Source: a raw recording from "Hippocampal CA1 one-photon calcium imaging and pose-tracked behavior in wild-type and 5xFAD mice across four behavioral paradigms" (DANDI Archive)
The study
A collection of 201 sessions from 47 mice, made for asking how hippocampal CA1 cells represent place, movement, objects and context across days, genotypes and treatments. Here a wild-type male, H02, 7 months old, with no drug mentioned, freely explores a round 98 cm arena with black floor stripes of different widths, in the first of two sessions.

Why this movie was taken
It is one routine recording of many, not chosen for its content. Dorsal CA1 is seen through a GRIN lens with a head-mounted miniscope; GCaMP6s brightens as calcium rises in active neurons. Left: fluorescence. Right: local dF/F above each pixel's 30th percentile, diffuse background removed (black 0, white +72.9%), so field-wide changes show only on the left. Pixels 2.53 µm; 169 frames, about 0.35 s apart, each averaging 7 raw frames, so faster changes are blurred; motion-corrected. The clip (0-59.52 s) starts 520 s into the session. Behaviour, not visible here: mostly 5-20 cm/s until 20 s, then mostly 0-5 cm/s, 12 cm/s in the last 2 s; rearing 20.0-23.9 s; centre zone 1.3-5.9 and 57.6-59.5 s, otherwise by the wall.

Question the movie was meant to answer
Which cells or regions change in calcium signal, when, and does this relate to locomotion, rearing or position?

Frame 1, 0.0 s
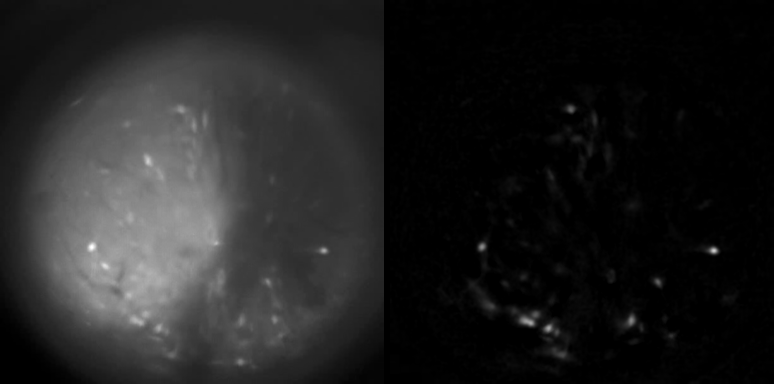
Neurons of dorsal CA1, probably mostly pyramidal cells, are signalling sparsely while the mouse moves along the arena wall, mostly at 5-20 cm/s in this part of the session. When these cells fire, especially in bursts, calcium enters through voltage-gated channels and binds GCaMP6s, whose slow decay turns each burst into a glow lasting a second or more. Entorhinal and CA3 inputs normally drive the excitation and local interneurons restrain it, so in other work only a small share of cells fires at any one place. The CAG promoter driving GCaMP6s is not specific to pyramidal cells, so some bright cells could be interneurons. The experiment asks whether cells here change with running, rearing or position.

A minority of compact spots, probably somata, stand above their own baselines: a cluster along one rim of the lens field, a few cells across the dim half, and one isolated bright cell there with a faint line beside it that may be a process. Other spots are bright in raw fluorescence but weak in dF/F, which suggests high resting indicator or steady activity rather than a current transient. One half of the tissue has far stronger diffuse fluorescence, probably from denser expression, out-of-focus neuropil or uneven optical access, so it need not be more active. Thin dark branches there are probably blood vessels absorbing light. One frame cannot separate rising from decaying calcium, or tie any cell to place.

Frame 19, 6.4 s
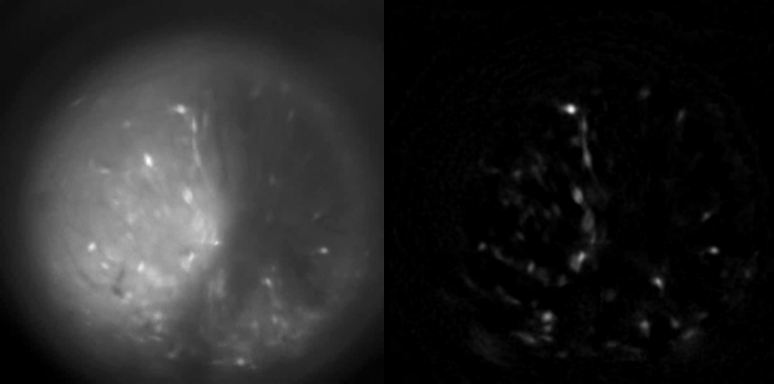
CA1 activity passes from one small group of cells to another while the mouse crosses the centre zone (1.3-5.9 s) and returns toward the wall. The cluster that was glowing along the rim fades within about a second. By 2.1 s several cells inward of it are active, as is a strong one at the border between the bright and dim halves. That border cell stays bright at 3.2 s, is much weaker by 4.3 s and is nearly gone by 5.3 s: a fast rise and slower fall, as expected of a spike burst followed by calcium clearance and GCaMP6s unbinding.

A cell near the opposite rim then brightens by 4.3 s and stays high, and by 6.4 s a chain of somata and thin processes, probably dendrites, lights up along the border. The isolated cell in the dim half dims gradually, so it was probably decaying from earlier firing.

Such turnover fits place cells handing over as position changes, but speed, heading or spontaneous bursts could also explain it, and one crossing cannot decide.

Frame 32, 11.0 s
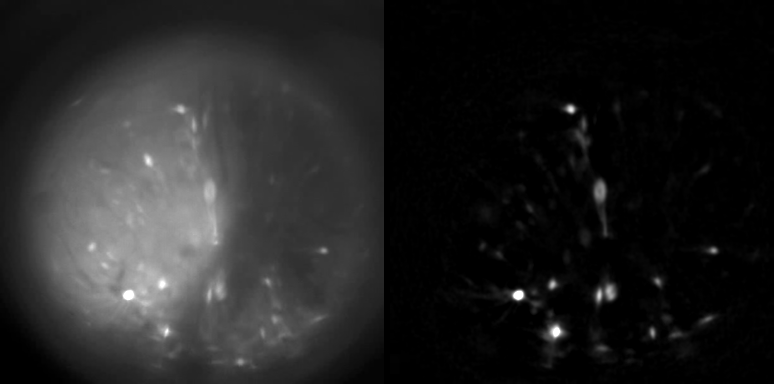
CA1 hands activity to a new set of cells while the mouse runs by the wall. The chain along the border breaks up over 2-3 s, its parts fading at different times, so it was probably several neighbours and not one branching cell. Just beyond its end, the border cell that fired during the centre crossing fires again: it is faint at 7.4 s, strong by 8.5 s, past the display limit until about 10 s and declining by 11.0 s. Its narrow neighbour flares with it at 8.5-9.2 s, dims, and then surges at 11.0 s as the first cell wanes, so the two probably receive partly separate drive.

A rim cell is bright by 9.6 s and stays so. A large oval soma on the border goes from faint to strong between 9.6 and 10.3 s, with calcium also raised in a tapering process, probably a proximal dendrite. Another cell jumps past the top of the display between 10.3 and 11.0 s, probably an intense burst.

The border cell has now fired in the centre zone and by the wall, so its firing is not tied to the centre as such. Staggered onsets without rearing argue against one shared trigger. Place-related firing remains possible, but the path is not visible. A cell near the far rim stays bright throughout, so not all activity turns over.

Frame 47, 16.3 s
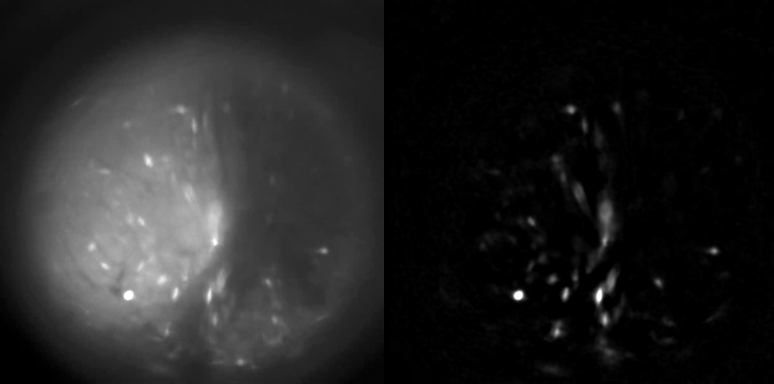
CA1 goes through two quick rounds of activation while the mouse keeps to the wall without rearing. The large border soma and its process stay active until 12.8 s, then fade together and are nearly gone by 15.6 s, supporting the idea that they belong to one neuron. Meanwhile a tight group in the bright half, with a thin curved process, flares at 14.2-14.5 s and is mostly down a second later, consistent with brief bursts.

Between 15.9 and 16.3 s several border cells rise together, including a broad soma that was silent one frame earlier, possibly lying out of focus. About nine of roughly 110 cells start in that one frame, more than independent firing would usually give, so shared excitation or released inhibition is plausible. The mouse is still moving, so the recruitment does not need stillness. The isolated dim-half cell stays steady, making a whole-field focus shift less likely.

The narrow cell of the adjacent pair stays near the display limit from 11.3 to 13.1 s, nearly disappears, then fires strongly again at 16.3 s. Whether its place or motor state recurred is unknown. The intense cell from 11.0 s still fills the display, but the unclipped glow around it peaks near 12.8 s and has halved by 15.6 s, so its firing has probably slackened already.

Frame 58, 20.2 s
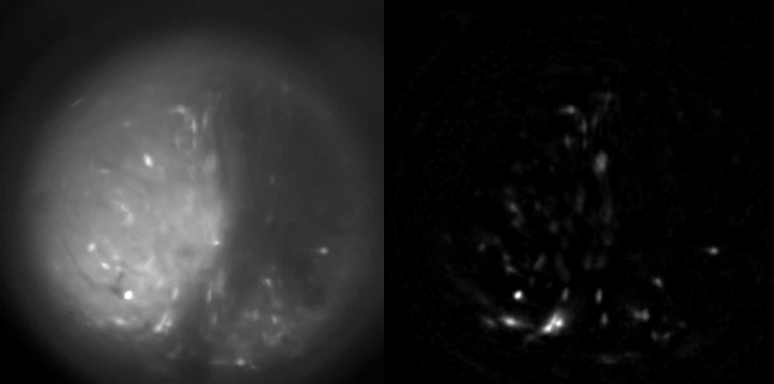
CA1 finishes the border burst and then recruits a rim group just as the mouse slows and rears (from 20.0 s). The broad border soma, its tapering end, the narrow cell below and that cell's neighbour all peak at 16.7 s, which supports a shared drive. They part only in decline: the broad soma falls to about half within a second, while the neighbour is still strong at 18.4 s. Another oval soma farther along the border stays faint from 17.0 to 19.1 s, then jumps to a peak at 19.8 s and halves by 20.5 s, with a broad process beneath it that fades faster. Small cells in the bright half trade weak transients. The intense cell drops visibly below the display limit after 18.8 s, the tail of a decay that began near 13 s.

Between 19.5 and 20.2 s, rim somata and elongated shapes flare together, probably from near-synchronous bursts, although elsewhere only a few cells start in any of these frames. One part was already rising at 19.5 s, so rearing itself may not be the trigger; slowing, preparation or place could be. Cells at the edge of this field look drawn out along the rim, as expected of lens astigmatism, so the elongated shapes need not be dendrites. Local tissue movement is possible, although the isolated dim-half cell holds steady. One coincidence cannot establish a rearing response.

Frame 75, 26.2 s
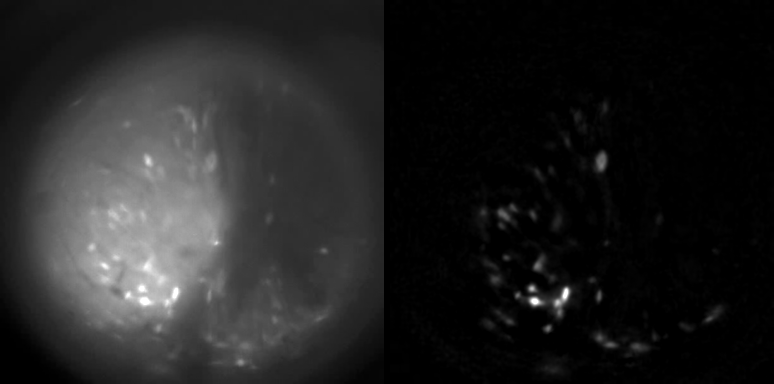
CA1 changes its active set as the mouse rears, holds it, then switches again once the rear ends. By 21.3 s the rim flare has shrunk and new somata light where the border meets the rim. A pear-shaped border soma follows by 22.3 s, as does a small cell in the dim half. This set fades only slowly through 24.1 s, so continued firing or GCaMP6s decay with little recruitment could both explain it.

Two dim-half cells that had glowed since the start now go dark. One falls from its usual level at 20.2 s to nothing by 22.7 s, and the isolated cell loses about four fifths of its signal by 24.1 s. Both had been lit throughout the running, so this could mark the end of locomotion, but stopping and rearing coincide and cannot be separated here.

After the rear, an elongated group on the far rim rises at 24.1 s. By 25.2 s the oval border soma from before the rear and two narrow cells below it are strongly active. A broad process beneath the oval soma, perhaps its apical dendrite, again fades faster than the soma, as expected of a thin compartment clearing calcium quickly. By 26.2 s a tight bright-half cluster dominates.

Slow movement makes synchronous ripple bursts plausible, but only electrical recording would show them. A focus shift during rearing could contribute too.

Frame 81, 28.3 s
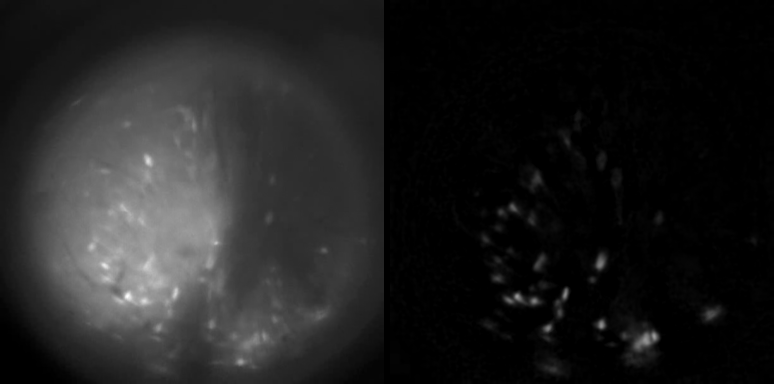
CA1 lets the post-rear burst run down and then recruits a new set near the border and rim while the mouse moves slowly by the wall. The tight bright-half cluster and the oval border soma both dim smoothly over about 2 s, with no new jumps, so their firing has probably mostly stopped while calcium clears and GCaMP6s unbinds. Neighbours beside the cluster brighten at 27.6-28.0 s as its strongest cell fades, so this patch is not silenced as a whole.

From 26.9 s a faint pear-shaped soma near the oval one appears together with a long thin process, which fits one weakly active neuron with calcium in its dendrite.

Another border soma climbs between 27.3 and 28.0 s, and a dim-half rim group flares at 28.0-28.3 s inside a diffuse haze, probably neuropil or deeper cells. No rearing occurs now, so rim flares do not require it. Shared excitation or a ripple burst could cause this one; local tissue movement remains possible.

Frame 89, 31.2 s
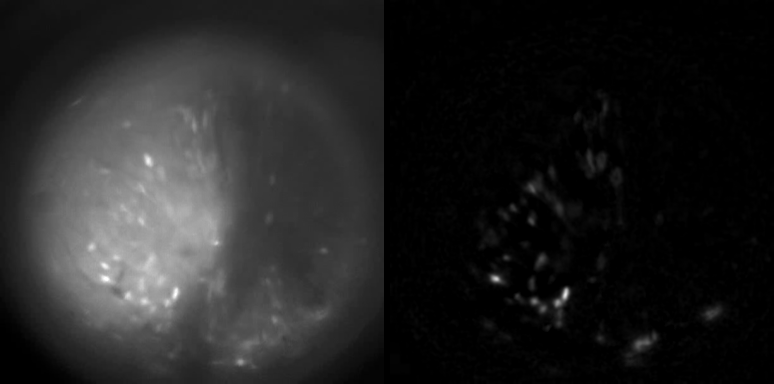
CA1 lets the border and rim burst die away and passes strong firing to single cells in the bright half, still without rearing and with the mouse slow by the wall. The border soma holds near its peak until 28.7 s, and the dim-half rim group is brightest at 28.3-28.7 s. The soma then fades almost completely over about 2.5 s, while the rim group declines, brightens briefly at 30.5 s and persists. The rim haze thins sooner than its cells, which would fit brief neuropil input, although out-of-focus light could also contribute.

New onsets are staggered: a mid-field cell peaks at 29.8 s, an elongated one jumps between 29.4 and 29.8 s to peak at 30.1 s, and a third, toward the outer edge, jumps at 30.1 s and peaks at 30.5 s. This order looks more like sequential bursts than one shared event, but sequence alone does not identify place coding or replay.

The pear-shaped soma and its long process fade and then brighten together at 30.1 s, strengthening the view that they are one neuron, although a slight focus change could mimic this.

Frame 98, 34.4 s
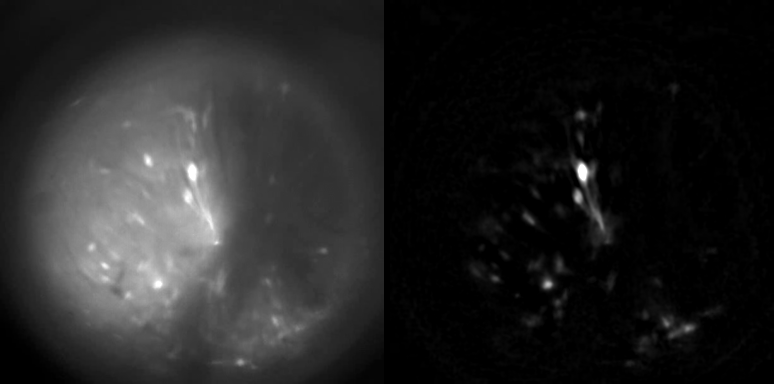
CA1 shifts activity from the bright-half cluster to a few border neurons while the mouse is slow by the wall and not rearing. At 31.9 s a soma with a thin process flares beside a diffuse patch, and both weaken by 32.6 s, so the patch is probably its out-of-focus arbor or neighbouring neuropil. At 32.9-33.3 s an elongated cell low on the border and several bright-half cells, some with thin tails pointing toward the border, fire together.

Two upper border somata then take over one after the other. The lower one is already rising at 33.3 s and strong by 33.7 s, when the upper is still silent. The upper jumps at 34.0 s and reaches the display limit at 34.4 s while the lower stays roughly level, so each probably has its own spike drive. Calcium is also raised in long processes converging below them. These are probably apical dendrites seen obliquely, filled by back-propagating spikes, although dendritic inputs could contribute.

Dim-half rim cells rise over the same second, which fits shared excitation or a ripple burst. The bright half's diffuse glow is lower by 34.4 s, so a general rise in fluorescence does not explain these signals.

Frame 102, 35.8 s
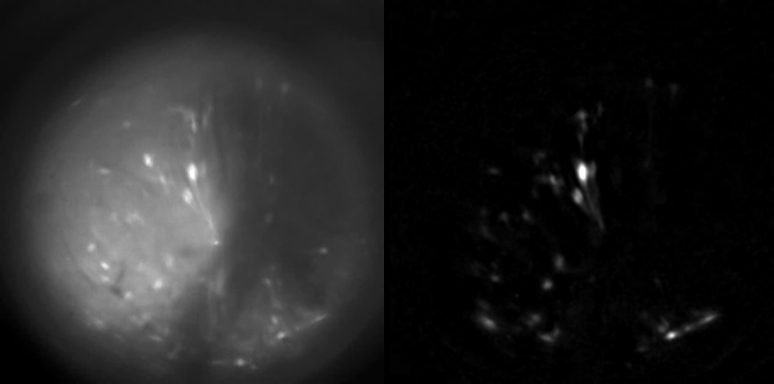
CA1 keeps the two border neurons active while a few other cells join them one after another, with the mouse still slow by the wall. The upper border soma stays near the display limit and the lower one weakens only slightly, so firing probably continues, or GCaMP6s is still decaying slowly. The far end of their converging processes and the haze around it fade sooner. This fits quicker calcium clearance in thin dendrites, or spikes that now invade them less.

In the dim-half rim group, a compact spot and a streak farther along the rim rise together by 34.7 s, peak near 35.1 s and start to decline. A spot between them had fired earlier and is fading, so this straight line is probably several aligned cells, drawn out along the rim by the lens, and not one soma with its dendrite.

A soma inward of the border pair appears at 35.1 s, with a thin process heading toward the border by 35.4 s. Bright-half rim cells strengthen by 35.8 s as a strong neighbour fades. These staggered onsets argue against a single population burst.

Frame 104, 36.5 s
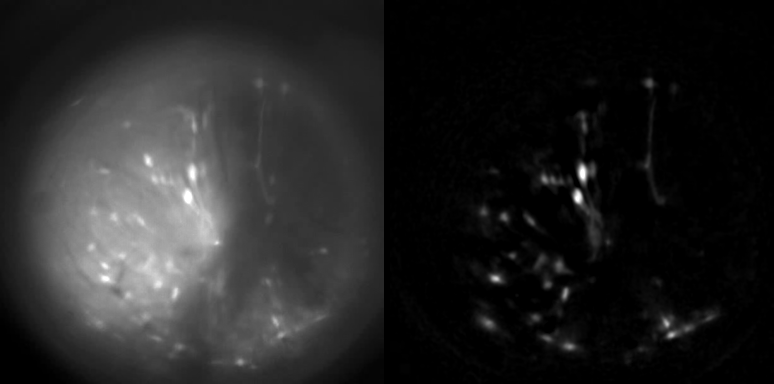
CA1 moves from staggered firing to broad co-activation in under a second, while the mouse stays slow by the wall without rearing. The lower border soma jumps between 35.8 and 36.1 s and stays strong as the upper one weakens slightly, which supports separate spike drives. About ten of roughly 110 cells start in the frame at 36.1 s, more than independent firing would usually give. Calcium spreads through the haze around the converging processes, and by 36.5 s many bright-half somata are active, including an elongated one near the border. The diffuse glow also rises by about a tenth, probably from neuropil and out-of-focus neurons. Shared excitation or a ripple-related burst could explain this.

In the dim half, a faint thread at 35.8 s fills along its length by 36.1 s, together with a spot at its rim end and a swelling midway. This is probably one neuron's long process, about 300 µm of it, invaded by spikes, though the spot need not be its soma.

The compact rim cell keeps fading as its neighbours brighten, so the recruitment is not universal, and a uniform brightness change is unlikely.

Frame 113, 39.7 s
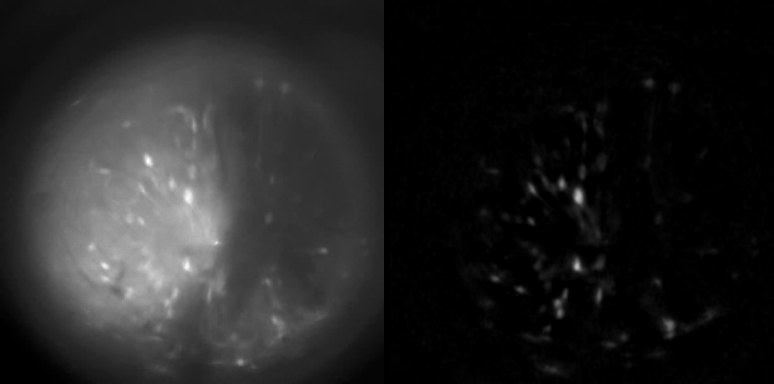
CA1 lets the broad co-activation run down over about 2 s and returns to separate firing by individual neurons, with the mouse still slow by the wall and not rearing. Recruitment is widest near 36.8 s, when an elongated bright-half soma and its thin tail jump together. That soma stays level until 37.9 s, so its firing probably continues, then falls to about a quarter of its peak by 39.7 s as calcium clears and GCaMP6s unbinds.

The two border somata decline together until about 38.3 s. The lower one then re-fires, sharply by 39.0 s, while the upper keeps fading, further evidence for separate spike drives. Calcium returns in the process below the lower soma at the same moment, so much of that signal is probably its own dendrite. From 39.3 s another border soma below it switches on.

The dim-half thread dims along its whole length at once, supporting a single neuron's process. Its rim spot outlasts it, which fits slower clearance in a larger compartment, or a separate cell.

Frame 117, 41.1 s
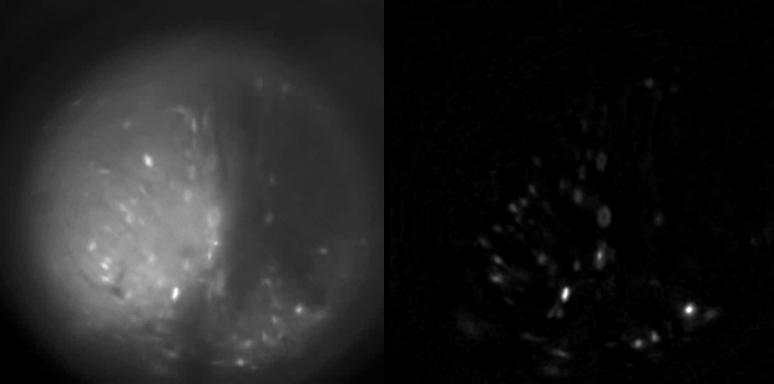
CA1 passes firing quickly between individual neurons while the mouse stays slow by the wall without rearing. The lower border soma and the one that had just switched on below it fade over about 1 s. The oval border soma seen at 19.8 and 25.2 s fires for a third time at 40.0 s, together with its broad process beneath. As before, the process is almost gone within two frames while the soma declines more slowly, consistent with quicker calcium clearance in a thin dendrite. Its bursts fall just before rearing, just after it and during quiet standing by the wall, so no single behaviour explains them.

Two much stronger onsets follow in different places. A compact dim-half cell near the rim rises at 40.4 s and peaks between 40.7 and 41.1 s. A narrow bright-half cell beside a weaker cluster switches on at 40.7 s. Both remain high at 41.1 s, probably from intense bursts at separate times.

At 41.1 s a border soma appears as a ring where the broad soma fired at 16-17 s, probably the same cell. The ring is also present in raw fluorescence, as expected if GCaMP6s fills the cytoplasm but is largely excluded from the nucleus. However, it measures roughly 35 by 50 µm, larger than a usual CA1 soma, so lens blur or stretching may help to form it. These staggered onsets at steady slow speed suggest cell-specific drive, but do not reveal its cause.

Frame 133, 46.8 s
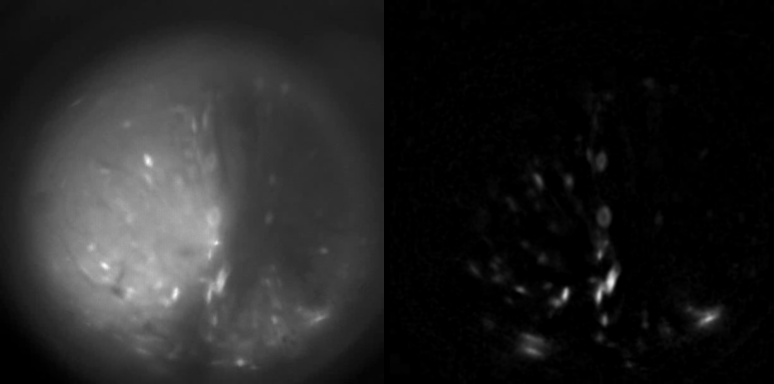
CA1 shifts from a rim burst through a quiet spell into new firing at several sites, although the mouse stays slow by the wall without rearing. By 42.2 s a haze and an arc of rim cells brighten where the border meets the rim. The haze thins first, probably because neuropil or deeper input was brief. The narrow bright-half cell stays intense until 43.9 s, consistent with continued firing, then weakens.

At 45.3 s, with most cells dim, the upper oval border soma fires for a fourth time with its broad process below. By 46.8 s the process is gone but the soma persists, again fitting faster calcium clearance in a dendrite. The ring-shaped soma fades by 45.0 s and returns as a ring, so the hollow belongs to that cell's image and not to one moment.

Two elongated cells lower on the border, weakly active at 43.9 s, now fire strongly but in turn: the larger jumps at 46.1 s and nears the display limit at 46.4 s, the narrow one peaks at 46.8 s. Separated rim patches rise at 46.4 and 46.8 s. These onsets spread over 0.7 s and are no more numerous than chance, so separate bursts fit as well as a shared or ripple-related drive. The patches' streaked shape suits lens stretching, and the tissue there does not visibly shift.

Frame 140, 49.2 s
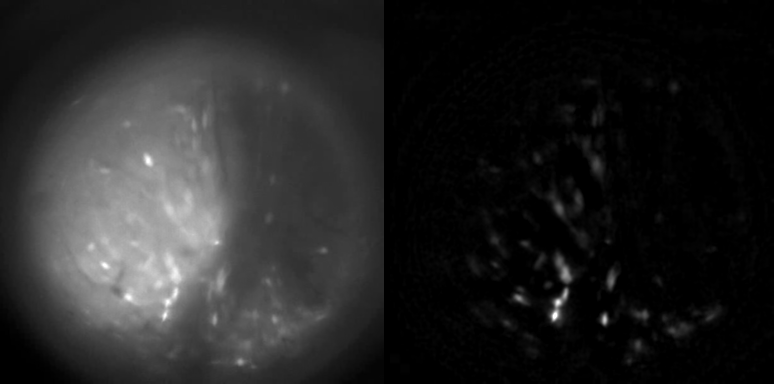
CA1 lets the activity at several sites run down and hands strong firing to neighbouring cells one at a time, while the mouse remains mostly slow by the wall without rearing. Of the two elongated border cells, the narrow one is nearly gone by 48.2 s while its larger partner fades gradually, still well above baseline at 49.2 s, so their firing or calcium clearance differs. The rim patches also decline over 1-2 s, which fits calcium decay better than a jerk of the tissue, though slow drift remains possible. The ring-shaped soma keeps its ring as it dims, which fits nuclear exclusion of GCaMP6s, although lens blur would also persist.

In the bright half, a cell jumps at 47.1 s beside one already active, partly fades, and fires again to stay intense at 48.2-48.9 s, probably through repeated bursts. A third, just beyond it, fires at 49.2 s. A compact border soma flares by 48.2 s next to a faint curved process that fades sooner, possibly its dendrite.

At 49.2 s a broad soma and elongated structures toward the border brighten together, suggesting shared excitation, though a focus shift could contribute.

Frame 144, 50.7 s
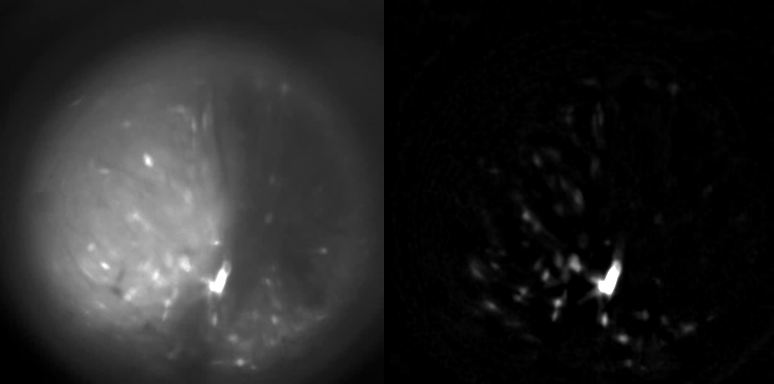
One border neuron fires with exceptional strength while the rest of CA1 quiets and the mouse stays mostly slow by the wall. It is the larger of the two elongated cells that fired at 46 s, and it had not fully recovered. Between 49.6 and 50.0 s its calcium surges past the display limit and stays there through 50.7 s. Clipping hides the soma's peak, but the unclipped glow around it keeps climbing until 50.7 s, so firing probably continued past the first frame.

A tapering process extends from one end and several short processes fan out from the other, a layout that suggests a pyramidal neuron with apical and basal dendrites filled together. In raw fluorescence, however, a small round body also brightens against its side and a faint ring at its far end, so neighbouring cells are probably merged into the patch. An intense burst or plateau potential with back-propagating spikes could drive the main cell. In other work plateaus can create new CA1 place fields, but large calcium transients often do not (PMC12483510), and this movie cannot test it.

The bright-half broad soma and nearby chain meanwhile fade, and the diffuse glow falls, so the surge is not a field-wide change. One inward neighbour strengthens only by 50.7 s, suggesting separate drive rather than a shared burst.

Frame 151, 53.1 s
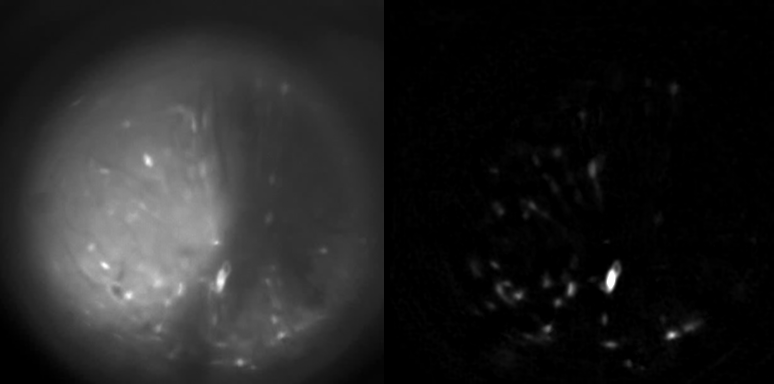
The strongly firing border neuron now recovers, and its fine processes lose calcium before its soma. The short fanned processes and the tapering far end fade mostly between 51.0 and 51.7 s, while the soma narrows but still clips the display at 53.1 s. Thin dendrites clear calcium faster because they have more membrane per volume, although scattered light shrinking with the signal would look similar. As the glare recedes, a small oval ring emerges at the soma's far end and a small round body at its side. They are probably overlapping cells, the ring perhaps with GCaMP6s excluded from its nucleus, so part of what I called its processes may belong to neighbours.

Elsewhere firing stays staggered while the mouse is mostly slow by the wall. An elongated bright-half cell with a long tail and a rim cell flare at 51.4 s, and another tailed soma strengthens at 52.8 s. The compact dim-half rim cell of 35 s switches on again at 53.1 s, this time with the outer streak of its line dark, which confirms that they are separate cells. A curved signal around a dark, vessel-like spot appears by 52.4 s; the spot's outline also changes, so a slight focus shift may contribute there.

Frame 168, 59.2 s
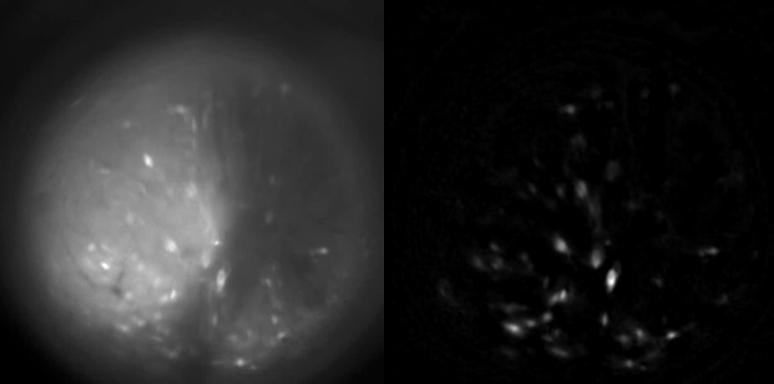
The strong border neuron fires again and then winds down, as CA1 moves from local bursts to broader recruitment. At 54.2 s the glow around it returns to about 70% of its first peak and the round body at its side brightens, probably from a renewed burst. The narrow elongated neighbour flares at 55.3 s and is nearly gone by 57.0 s, while the main soma declines slowly and largely leaves the display limit by 59.2 s. The adjoining oval keeps its ring as the glare fades, strengthening the case for a second cell.

A tight bright-half group rises at 54.2 s, peaks at 54.9 s and fades by 57.0 s. Rim cells take over from 56.3 s, before the mouse enters the centre at 57.6 s, so entry cannot be their trigger. By 59.2 s, with the mouse in the centre and moving faster, several border, bright-half and rim somata are active and the diffuse glow is rising again.

The isolated dim-half cell, dark since the mouse stopped running, relights from 57.7 s, and the far-rim cell brightens by 58.8 s. Both glowed through the first 20 s of movement, so speed-related drive is plausible for them. The active set as a whole does not resemble the first centre visit more than the seconds just before, and two visits are too few to test place.

